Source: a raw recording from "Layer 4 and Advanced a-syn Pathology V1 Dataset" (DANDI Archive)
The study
Alpha-synuclein preformed fibrils, which seed Lewy-like aggregates, were injected into mouse primary visual cortex (V1). Neuronal calcium was then imaged in living mice, in layer 4 at 3-6 months after injection and, in another mouse line, at a later stage of pathology.

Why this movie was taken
It is one of many recordings collected to follow neuronal activity; it was not chosen for what it shows and may be uneventful. It is a spontaneous activity run in a live Scnn1a-Cre:GCaMP8s mouse, 3 months after injection; whether it received fibrils or was a control is not stated. GCaMP8s, mainly in layer 4 excitatory neurons, brightens when they fire; it does not label aggregates. Left: two-photon fluorescence, fixed contrast. Right: the same field as dF/F above each pixel's 30th percentile in this clip, 0% (black) to +89% (white), with extra smoothing and dim pixels damped; fine speckle is noise and embossed edges are tissue motion. The clip spans 0-59.6 s in 150 frames, about 0.4 s apart, each averaging 4 raw frames (10 Hz); it is an excerpt (raw frames 2016-2615 of 3000). Frames were rigidly aligned; bleaching was not corrected. Depth and scale are not recorded; the view may be rotated or mirrored. Averaging blurs fast events.

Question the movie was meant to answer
What spontaneous calcium activity, if any, occurs in this V1 field, where and when, and is any of it shared between cells?

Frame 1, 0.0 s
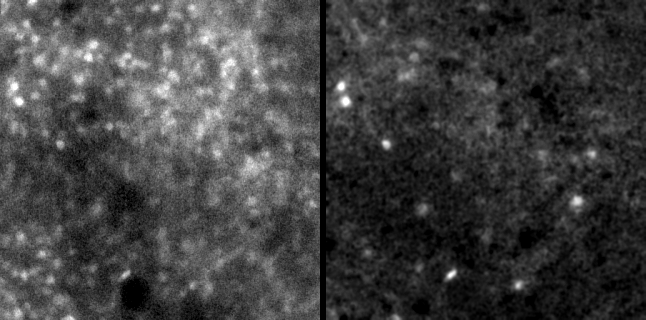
Excitatory neurons, mostly in layer 4 of V1, fill this field, packed densely in some patches and sparsely in others. The round dark void beside one elongated bright profile is probably a blood vessel, which excludes the sensor. Layer 4 cells normally receive thalamic input and excite one another and the upper layers, while inhibitory interneurons, largely unlabelled here, keep their firing sparse. Each spike opens voltage-gated calcium channels, and GCaMP8s brightens as calcium binds, then dims as pumps and exchangers clear it. With no stimulus imposed, activity should reflect ongoing thalamic and recurrent drive and the animal's behavioural state. Fibril-seeded alpha-synuclein could disturb synaptic release and this balance, but this mouse's treatment is unknown and aggregates are not labelled.

The clip opens with diffuse signal already raised across the field, about 13% above its floor, so some shared activity is probably under way in labelled axons and dendrites. Against it only a few cells are well above their own baselines: two close neighbours, a more isolated cell nearby, the elongated profile next to the void, and two or so others far across the field. Many somata that are bright in raw fluorescence show little dF/F, so their brightness probably reflects resting calcium or sensor expression more than current firing. The neighbouring pair may share input, but one frame cannot separate that from coincidence, or tell a rising transient from a decaying one.

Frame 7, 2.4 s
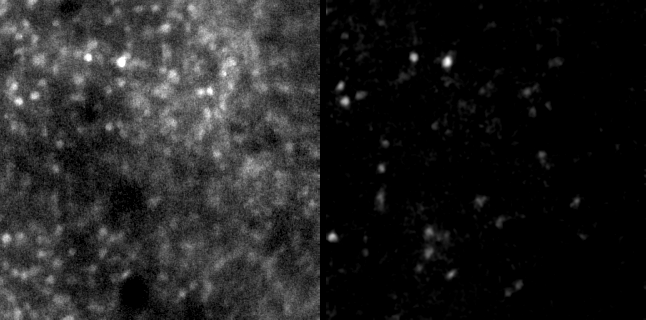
Spontaneous firing passes through a sparse subset of neurons one after another while a shared signal, raised from the start, dips and then peaks near 1.6 s. One soma, already partly raised, becomes very bright by 0.4 s, stays so to 2.0 s and then starts to fade. A nearby soma and a weaker cell beside the original pair follow by 0.8 s. The nearby soma stays bright to 2.4 s. Both probably kept spiking, because calcium from a single spike should clear sooner. The original pair also stays raised before weakening, while the isolated cell and the vessel-side profile strengthen at 0.4 s and decay earlier.

Diffuse signal dips at 1.2 s. Around 1.6 s, several scattered cells brighten within one sampling step as it rises most over the dense patch, where the step is about twice that elsewhere. Shared thalamic or recurrent drive probably explains this, although slight tissue movement near 1.2-1.6 s, suggested by embossed edges, could also bring some cells into focus. By 2.4 s the diffuse signal has collapsed across the field while active somata remain visible. Resting somata stand out from their surroundings as much as before, so falling neuropil activity explains the collapse better than a loss of focus or brightness.

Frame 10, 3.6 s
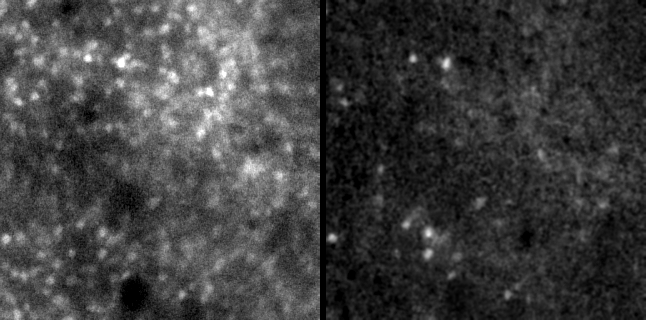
The population first quiets, then a widely shared rise arrives in a single 0.4 s step. Through 3.2 s, active somata mostly fade gradually, as expected when firing slows and calcium is cleared, although two bright cells beside the dense patch outlast most others, probably through continued spiking. At 3.6 s diffuse fluorescence rises by about a fifth almost everywhere, most clearly in and below the dense patch. Inactive somata gain little contrast against this brighter background, as expected if calcium rises in the surrounding axons and dendrites; a brighter or better focused image would have raised both together.

A small group of neighbours on the void's side of the field behaves more distinctly. Two somata that had faded brighten again together, and a third joins beside them, rising well above the diffuse signal, so local co-firing is likely. The broad component could be axons and dendrites carrying shared thalamic, recurrent or arousal-related drive. In layer 2/3 of mouse V1, neuropil calcium fluctuations are likewise coherent over at least 200 micrometres [PMC5519560].

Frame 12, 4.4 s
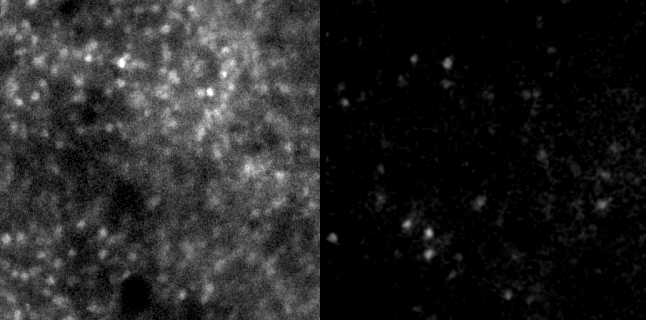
The shared rise ends within 0.8 s, while a sparse set of cells keeps its calcium raised. Diffuse fluorescence falls at 4.0 s and is mostly below the dF/F floor by 4.4 s, except for a weak remnant on the side of the field beyond the dense patch. That is consistent with synchronous input to the neuropil stopping. Fine axons and dendrites can clear calcium faster than cell bodies because they have more membrane for their volume. Inactive somata lose almost no contrast as the background falls, which argues against a brightness or focus change.

The three co-active neighbours near the void outlast it. Two dim gradually while the third holds nearly steady, so their signal is largely their own rather than surrounding neuropil, and the third probably spiked longer. A soma beside a persistently bright cell near the dense patch stands out at 4.0 s, then weakens. Broad surges have now peaked twice about 2 s apart, too few to call a rhythm.

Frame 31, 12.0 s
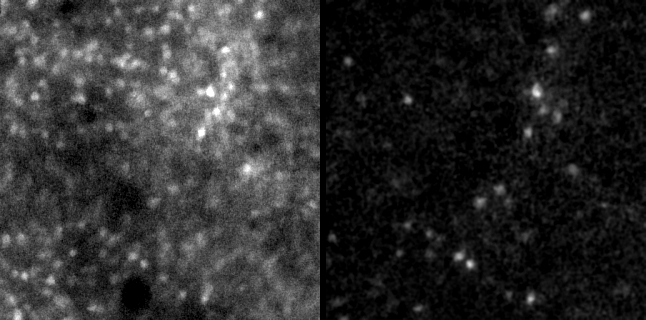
Activity moves from broad surges to two local groups of cells that stay active for seconds. In the dense patch, one soma is already raised at 4.8 s and very bright from 6.4 s, when several close neighbours join. Another soma farther along the patch is active by 8.0 s. Most of this group weakens in an uneven way from about 10 s, but one member rises again at 12.0 s as the first soma dims, so the cells share an active period without firing in lockstep.

On the void's side, the earlier trio dims while one soma beside it switches on strongly at 6.4 s, holds for about 1.5 s and then declines unevenly. An adjacent pair nearer the void follows by 6.8 s and remains raised to 12.0 s, as does a separate cell on the void's far side. Signals this long probably need repeated spiking, since GCaMP8s typically clears a single spike much sooner.

Local recurrent excitation or common thalamic input could sustain such groups. Their different timing argues against one focus shift, though blur from neighbouring cells or neuropil may exaggerate co-activity in the crowded patch.

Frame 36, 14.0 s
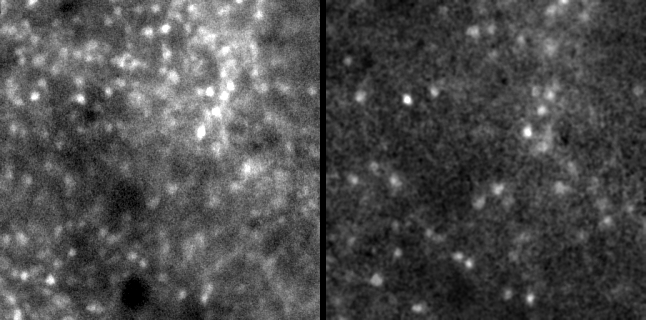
Activity alternates between cells of the dense patch, and firing also starts in distant cells within the same 0.4 s step. At 12.8 s the soma that led the earlier patch bout brightens again and stays high to 14.0 s, probably through repeated spiking. A near neighbour is active with it, while the soma that had just taken over fades. In that step a pair well outside the cluster switches on and then slowly decays, and an isolated cell across the field, already weakly active, jumps and stays bright. Such separated co-onsets could reflect common thalamic or long-range cortical drive, but only a handful of cells start together, so coincidence remains possible. A weak diffuse rise accompanies them and then subsides, while these somata stay distinct.

At 14.0 s a stronger broad rise returns in one step, with several scattered somata newly visible above it. This resembles 3.6 s, again consistent with shared neuropil input. The void-side pair stays raised with little change, so its firing is probably independent of the patch's turnover.

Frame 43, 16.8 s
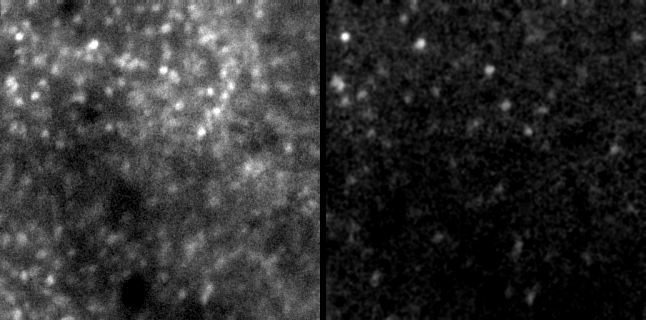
The third shared rise lasts longer than the earlier ones, and different neurons join it in turn. Diffuse signal stays raised from 14.0 to 16.4 s, with a partial dip at 15.6 s. At 14.4 s a group at the edge far from the dense patch, a cell on the opposite edge and somata beyond the void brighten together. This is the largest joint onset so far, with more cells starting in one step than independent firing would give. One more cell beside the patch is strongly active from 14.8 s. Such scattered recruitment favours common drive, perhaps a longer bout of arousal or cortical activation, although behaviour is not shown.

As that first set fades, two widely separated cells on the side away from the void are strongly active by 16.0 s, when diffuse signal rises again, and a cell near the patch peaks at 16.4 s. Diffuse signal falls most around the void and is low almost everywhere by 16.8 s, while the late cells dim more slowly. Shared input is probably ending, leaving somatic calcium to clear, though resting somata also lose some contrast here, so slight movement or defocus could contribute.

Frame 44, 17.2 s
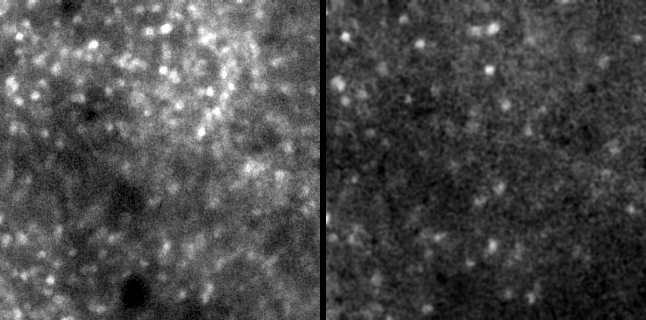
A fourth shared rise begins within one 0.4 s step, right after diffuse signal had dipped, so the population seems to have paused only briefly before common drive returned. Diffuse fluorescence climbs across the field, in and around the dense patch and at least as strongly near the void, probably reflecting calcium in active axons and dendrites.

Different somata join this time. A close pair at the patch's edge switches on together, as does a cell between the patch and the void, with weaker cells scattered elsewhere. One soma beside the patch, already active, brightens further. Meanwhile several cells from the previous bout, including the two widely separated ones, hold or dim despite the raised background, as expected if they have slowed firing and are clearing calcium.

These opposite changes argue against a simple brightness shift. However, resting somata regain contrast in this step about as much as the background rises, so recovery from slight movement or defocus at 16.8 s may account for part of it. The spacing of the four rises is irregular, not rhythmic.

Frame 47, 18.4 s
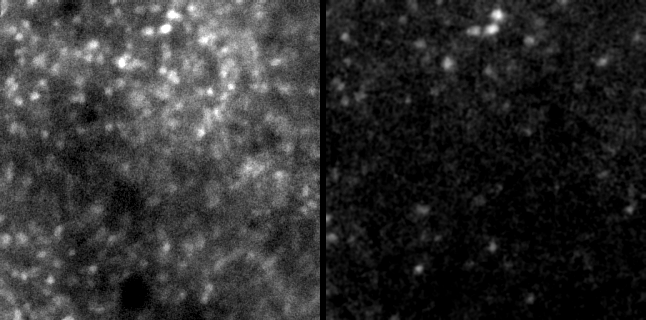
The fourth shared rise is brief, and firing contracts to a few cells that switch on even as the common signal falls. Diffuse fluorescence drops by 17.6 s and is near the floor across most of the field by 18.4 s. The soma beside the patch and the cells between patch and void fade with it, probably because their firing stopped and calcium is being cleared.

The close pair at the patch's edge instead strengthens at 17.6 s, the weaker member catching up, then dims as a third neighbour switches on beside them at 18.4 s. This staggered local recruitment fits recurrent excitation or shared input reaching cells with different thresholds. Elsewhere, one soma near the patch and another near the void become active together at 18.0 s, and another on the void's side follows at 18.4 s. These onsets against a falling background show that somatic firing does not simply track the diffuse signal, and a field-wide brightness change cannot explain them.

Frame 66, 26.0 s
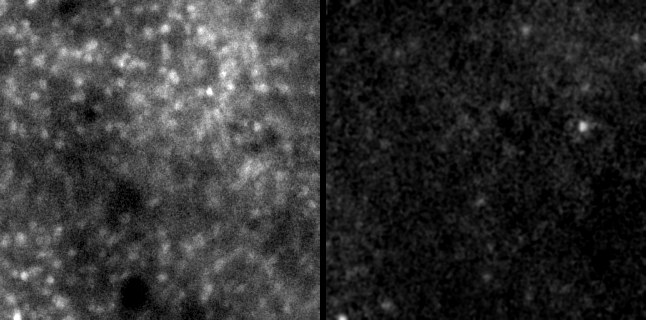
The population falls into its deepest lull so far, then restarts with weak common drive and only a few firing cells. The trio at the dense patch's edge is still active at 19.6 s but barely visible by 22.4 s, as expected when spiking stops and calcium is cleared. The soma between patch and void fires again at 19.2 s and stays active for about 2 s before fading. By 22.4 s diffuse signal is below its floor almost everywhere, no lower than at 2.8 s, but far fewer somata remain active, probably because thalamic and recurrent drive have fallen together. Inactive somata keep their contrast, so the quiet is not a loss of focus or brightness.

One cell at the field's edge on the void's side is nevertheless weakly on at 22.4 s and is brighter at 26.0 s, so it fires largely independently of the common signal. Weak diffuse signal returns by 23.6 s. Beyond the dense patch, a soma is strongly active by 24.4 s and stays bright, while a close neighbour fades. At 26.0 s diffuse signal is modestly raised over the patch, but few somata there join, so the returning input probably drives only sparse or out-of-focus cells.

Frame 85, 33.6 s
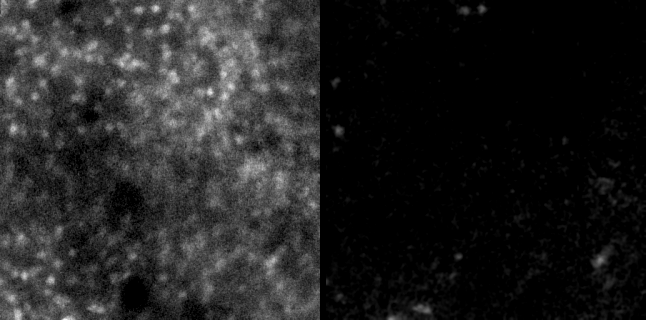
The population surges briefly, falls silent, restarts slowly, then returns to a lull, while a few cells keep firing across these changes. Diffuse signal peaks at 26.4 s with the strongly active cell beyond the dense patch. By 27.2 s it is below its floor almost everywhere, that cell is fading and hardly any other soma is active, as expected when spiking slows and calcium is cleared. A far cell on the void's side of the field switches on by 28.4 s and is still raised at 33.6 s, as is another near the void from 29.2 s, so both probably spike repeatedly.

At 30.4 s the vessel-side elongated profile and a soma right beside it switch on together as the other cell near the void strengthens. This happens while diffuse signal is still near its floor, so it looks like local shared input rather than part of a field-wide surge. Both profiles peak with the diffuse signal at 31.2 s and then decline. A close pair at the opposite edge is active by 32.4 s, after that peak, again showing selective recruitment. The diffuse signal can itself come from spiking axons, dendrites and out-of-focus cells, so few active somata does not mean no spiking. A weak, uneven remnant is left at 33.6 s.

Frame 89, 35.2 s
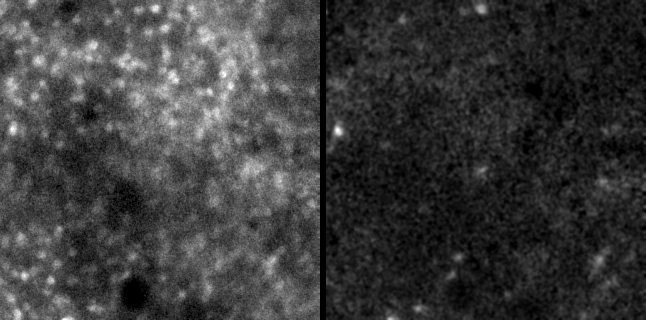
Common drive returns to the population after a last dip at 34.0 s, this time building over about a second rather than in one step. Diffuse signal reappears weakly at 34.4 s, slightly stronger by 34.8 s on the side away from the dense patch, and is raised by about a fifth of its level across almost the whole field at 35.2 s. Its gradual, slightly uneven start suggests input recruiting regions in turn.

A soma at the field's edge, far from the dense patch, leads the rise, brightening steadily from 34.0 s while its surroundings are still silent, so its calcium is probably accumulating over repeated spikes. In the close pair at the opposite edge, one cell strengthens while its partner barely changes, and the vessel-side elongated profile brightens again. Near mid-field, one profile switches on at 35.2 s. A bright soma in the dense patch, already at its floor, does not rise with its surroundings and so stands out as a dark gap, as expected of a cell that is not firing. Few somata join, so most of the shared signal is probably neuropil.

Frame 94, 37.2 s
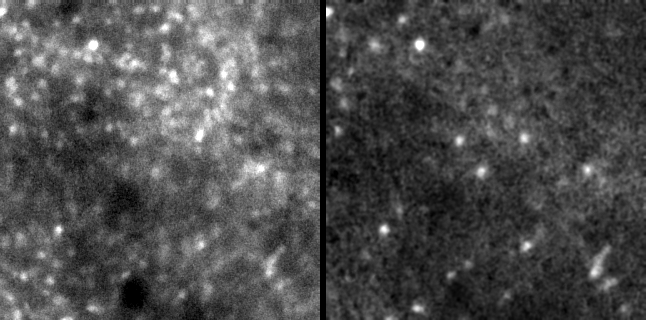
The renewed common drive now recruits firing cells, one set after another over about 1.5 s. At 35.6 s the diffuse signal shifts rather than grows, easing slightly beyond the dense patch while rising on the other side, with a local glow beside the patch. It then rises broadly at 36.0 s and stays raised to 37.2 s, probably as axons, dendrites and out-of-focus cells become active together.

Somata follow on different schedules. One among the cells away from the void starts at 35.2-35.6 s and is very bright from 36.4 s. At 36.4 s a distant soma on the void's side switches on in one step, while two neighbours at the patch's edge stand out. One of that pair fades by 36.8 s while the other strengthens. The mid-field profile builds gradually, and two more cells join at 37.2 s. An elongated profile, perhaps a soma with its dendrite, also brightens.

The edge cell that led the rise dims meanwhile, so this is not a uniform brightness change. Shared input probably reaches cells with different thresholds, with recurrent excitation adding to the stagger.

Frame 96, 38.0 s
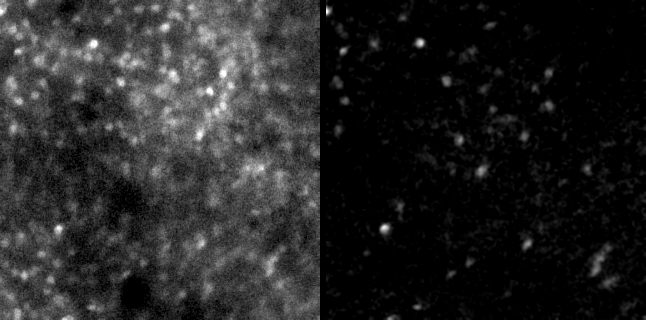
The shared drive ends within 0.8 s, and its last phase overlaps with activity in a new set of cells in the dense patch. Diffuse fluorescence falls at 37.6 s and is near its floor almost everywhere by 38.0 s, with a faint remnant in and below the patch, as expected when axons and dendrites stop firing and clear calcium.

Several patch somata that were indistinguishable from their surroundings, including two close neighbours, stand out at 37.6 s despite the falling background, then dim but persist. Their own signal rises in that step while inactive somata keep nearly the same contrast, so they are probably late recruits responding to recurrent input rather than cells revealed by a focus shift.

Most somata recruited earlier dim together while staying visible, and the elongated profile weakens along its length. An isolated soma on the void's side holds its signal best, probably through continued spiking. The common dimming partly reflects lost surrounding neuropil signal, so it does not show that every cell stopped firing.

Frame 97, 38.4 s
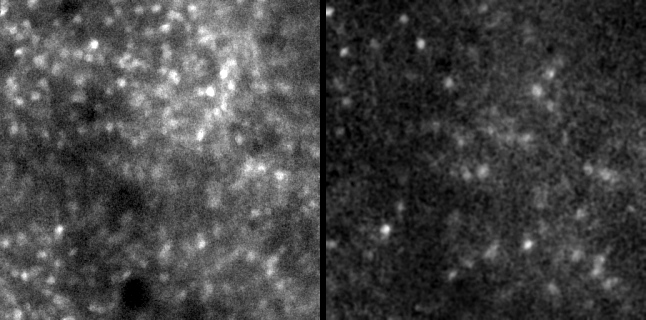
Common drive returns to the population within one 0.4 s step of its collapse, much as it did at 17.2 s, so the pause was probably only a brief gap in shared input. Diffuse signal rises across nearly the whole field, consistent with axons, dendrites and out-of-focus cells becoming active together.

A few cells rise well above it. One soma in the dense patch switches on, and beyond the patch another brightens beside a weakly active neighbour. Several fainter profiles appear on the same side of the field, while a soma already active there strengthens. These fresh recruits probably received enough added drive to spike.

In contrast, one cell below the patch and another within it lose prominence despite the higher background, suggesting that they are clearing calcium. The isolated void-side soma stays bright, probably through continued spiking. These mixed responses argue against a pure brightness shift. Inactive somata gain almost no contrast as the background climbs by a fifth, so refocusing does not explain the return either.

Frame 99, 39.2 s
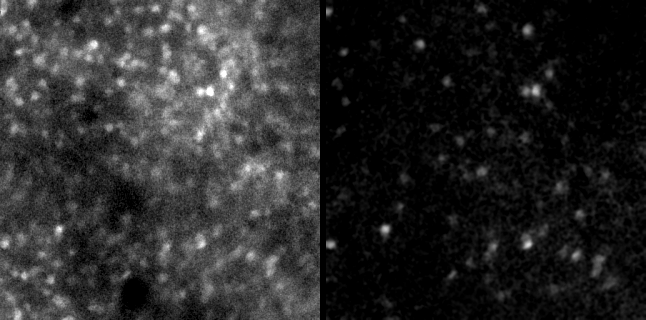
Common drive to the population ends again within 0.8 s, while a few cells start or continue firing as it fades. Diffuse signal is already weaker at 38.8 s and near its floor almost everywhere by 39.2 s, with a faint remnant beyond the dense patch, so this shared rise was as brief as the fourth.

In the dense patch, the recently activated soma brightens at 38.8 s as an immediate neighbour becomes clearly active, and both persist more weakly at 39.2 s. A cell at the patch's far edge brightens in the same step and holds its own signal as the neuropil clears. Such late recruitment suggests local recurrent excitation, or shared input reaching cells with different thresholds. The elongated profile beside the void is bright only until 38.8 s, and a mid-field cell appears and then weakens.

Beyond the patch, an earlier active cell and its neighbour fade, probably clearing calcium. The isolated void-side soma stays fairly bright, dimming only slightly, so it is probably still spiking. These opposing changes cannot come from a field-wide brightness shift alone.

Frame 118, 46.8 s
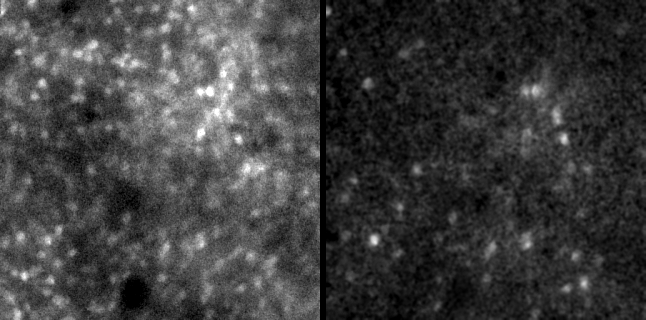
The population runs at a low level, drops into a lull, then common drive returns twice in short surges, with one neuron at the dense patch's lower margin firing most strongly. That soma shows a modest transient from 39.6 to 40.8 s, as two edge cells active around 35 s fire again during a weak, regional rise in diffuse signal. It falls silent by 43.2 s as most of the field reaches its floor, then is very bright at 44.4 s amid broad diffuse signal. It stays prominent at 45.6 s after the diffuse signal has collapsed, dims by 46.4 s, and partly recovers with the second surge at 46.8 s. This suggests a burst of spikes, calcium clearance and renewed firing, and cannot be a brightness shift.

At 46.8 s the adjacent patch pair active at 39.2 s lights up together again, with another neighbour below, and scattered cells elsewhere start in the same step, more than independent firing would give. Repeated co-activation favours shared input or mutual excitation, though the pair's closeness limits that inference. On the void's side, the earlier persistent soma has faded by 41.6 s, and a different cell close to it is now bright.

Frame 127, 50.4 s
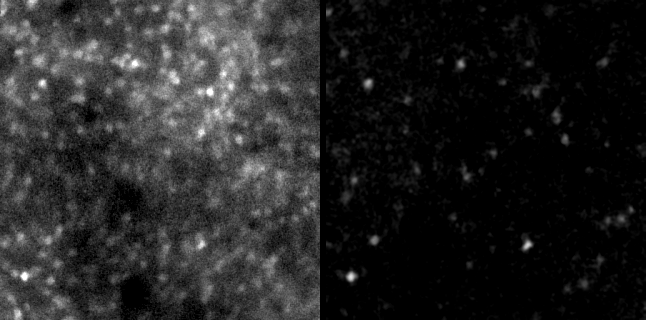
Common drive to the population dips, returns at a modest level for nearly two seconds and then collapses, while firing passes between cells across the field. Diffuse signal is low at 47.2-47.6 s, stays raised from 48.0 to 49.6 s and is near its floor almost everywhere by 50.0-50.4 s. The patch pair remains bright at 47.2 s, then dims together from 47.6 s, as expected when spiking slows and calcium is cleared.

After the pair fades, one soma between patch and void switches on at 48.0 s and another far across the field, building since 46.8 s, becomes very bright; both stay active, probably through repeated spiking. A different isolated soma is strongly active from 48.4 to 49.2 s as another switches on beyond the patch. On the void's side, the bright cell gradually dims while a neighbour builds from 48.8 s and stays bright at 50.4 s, when the background has gone.

Such staggered turnover suggests selective recruitment under shared drive. Inactive somata keep their contrast through the final collapse, so it probably reflects falling neuropil activity rather than defocus.

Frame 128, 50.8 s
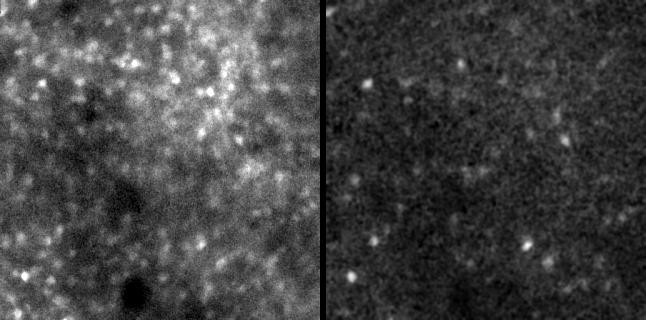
Common drive returns to the population in one 0.4 s step, the third such abrupt recovery after 17.2 and 38.4 s. Diffuse signal rises by about a fifth, evenly across the field rather than strongest over the dense patch, while inactive somata gain only about 5% in contrast and the tissue hardly moves. Calcium in a widely distributed mesh of axons and dendrites explains this better than refocusing, which would sharpen the cells more than it brightens their surroundings. The near-silence at 50.4 s was therefore probably a real, brief gap in shared input.

Individual neurons respond selectively. A soma at the patch's lower margin strengthens while its elongated neighbour gains less and loses prominence. A cell beside the persistently bright soma between patch and void rises from its floor to about 50% dF/F, and a few others switch on elsewhere, while several weak patch profiles sink into the background. Only a few cells start in this step, so the shared input probably reaches firing threshold in a small minority. The brightest isolated cells persist through both states, so their raised calcium probably reflects continued firing or slow clearance.

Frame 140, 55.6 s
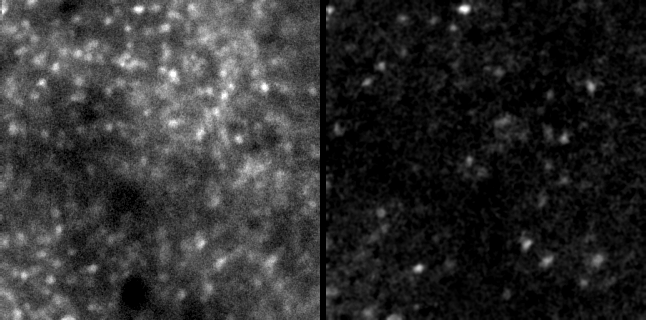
Common drive returns and recruits widely separated cells almost together, then activity passes through the dense patch and largely subsides. Diffuse signal stays modest from 51.2 to 52.0 s. Two somata at the field's edge and the patch's lower-margin soma strengthen by 52.0 s and, with the partner of a far isolated cell, are strongly active by 52.4 s, before diffuse signal peaks at 52.8-53.2 s. Such distant co-activation suggests shared thalamic or cortical input rather than local spread alone, with firing axons and dendrites probably adding to the broad glow.

At 54.0 s the glow concentrates over the patch, and many cells start in that one step, more than independent firing would give. Different patch neighbours peak between 53.2 and 54.8 s, before the lower-margin soma dims from 54.8 s, consistent with recurrent recruitment. Between patch and void, the persistent soma nearly fades while its neighbour stays bright, then reappears at 54.4 s, so the two fire separately. Diffuse signal is low by 54.8 s, while inactive somata keep their contrast, which argues against defocus. One edge soma and a cell nearer the void remain bright at 55.6 s, probably still spiking.

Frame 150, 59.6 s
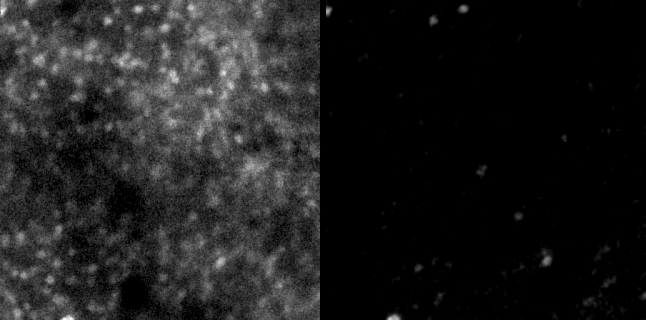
Firing concentrates in two separated groups of neurons, then spiking winds down as the population enters another lull. By 56.4 s the edge soma is still very bright and its neighbour has switched on beside it. Across the field, a compact pair of profiles on the void's side intensifies too, while a soma beside it fades and another nearby appears. This timing fits shared input reaching selected cells, although chance overlap remains possible.

Diffuse signal falls to its floor by 56.8 s, yet the edge neighbours dim gradually until 59.6 s, probably through tapering spiking and calcium clearance. The compact pair instead stays raised, strengthens again at 58.0-58.4 s during a weak regional rise, then dims. A different edge soma on the void's side, already weakly raised, brightens at 58.4 s and is still on at the end, so these cells are not following one brightness change.

Over the minute, sparse cell-specific activity overlaps with irregular shared surges, but fibril effects cannot be inferred without treatment information.

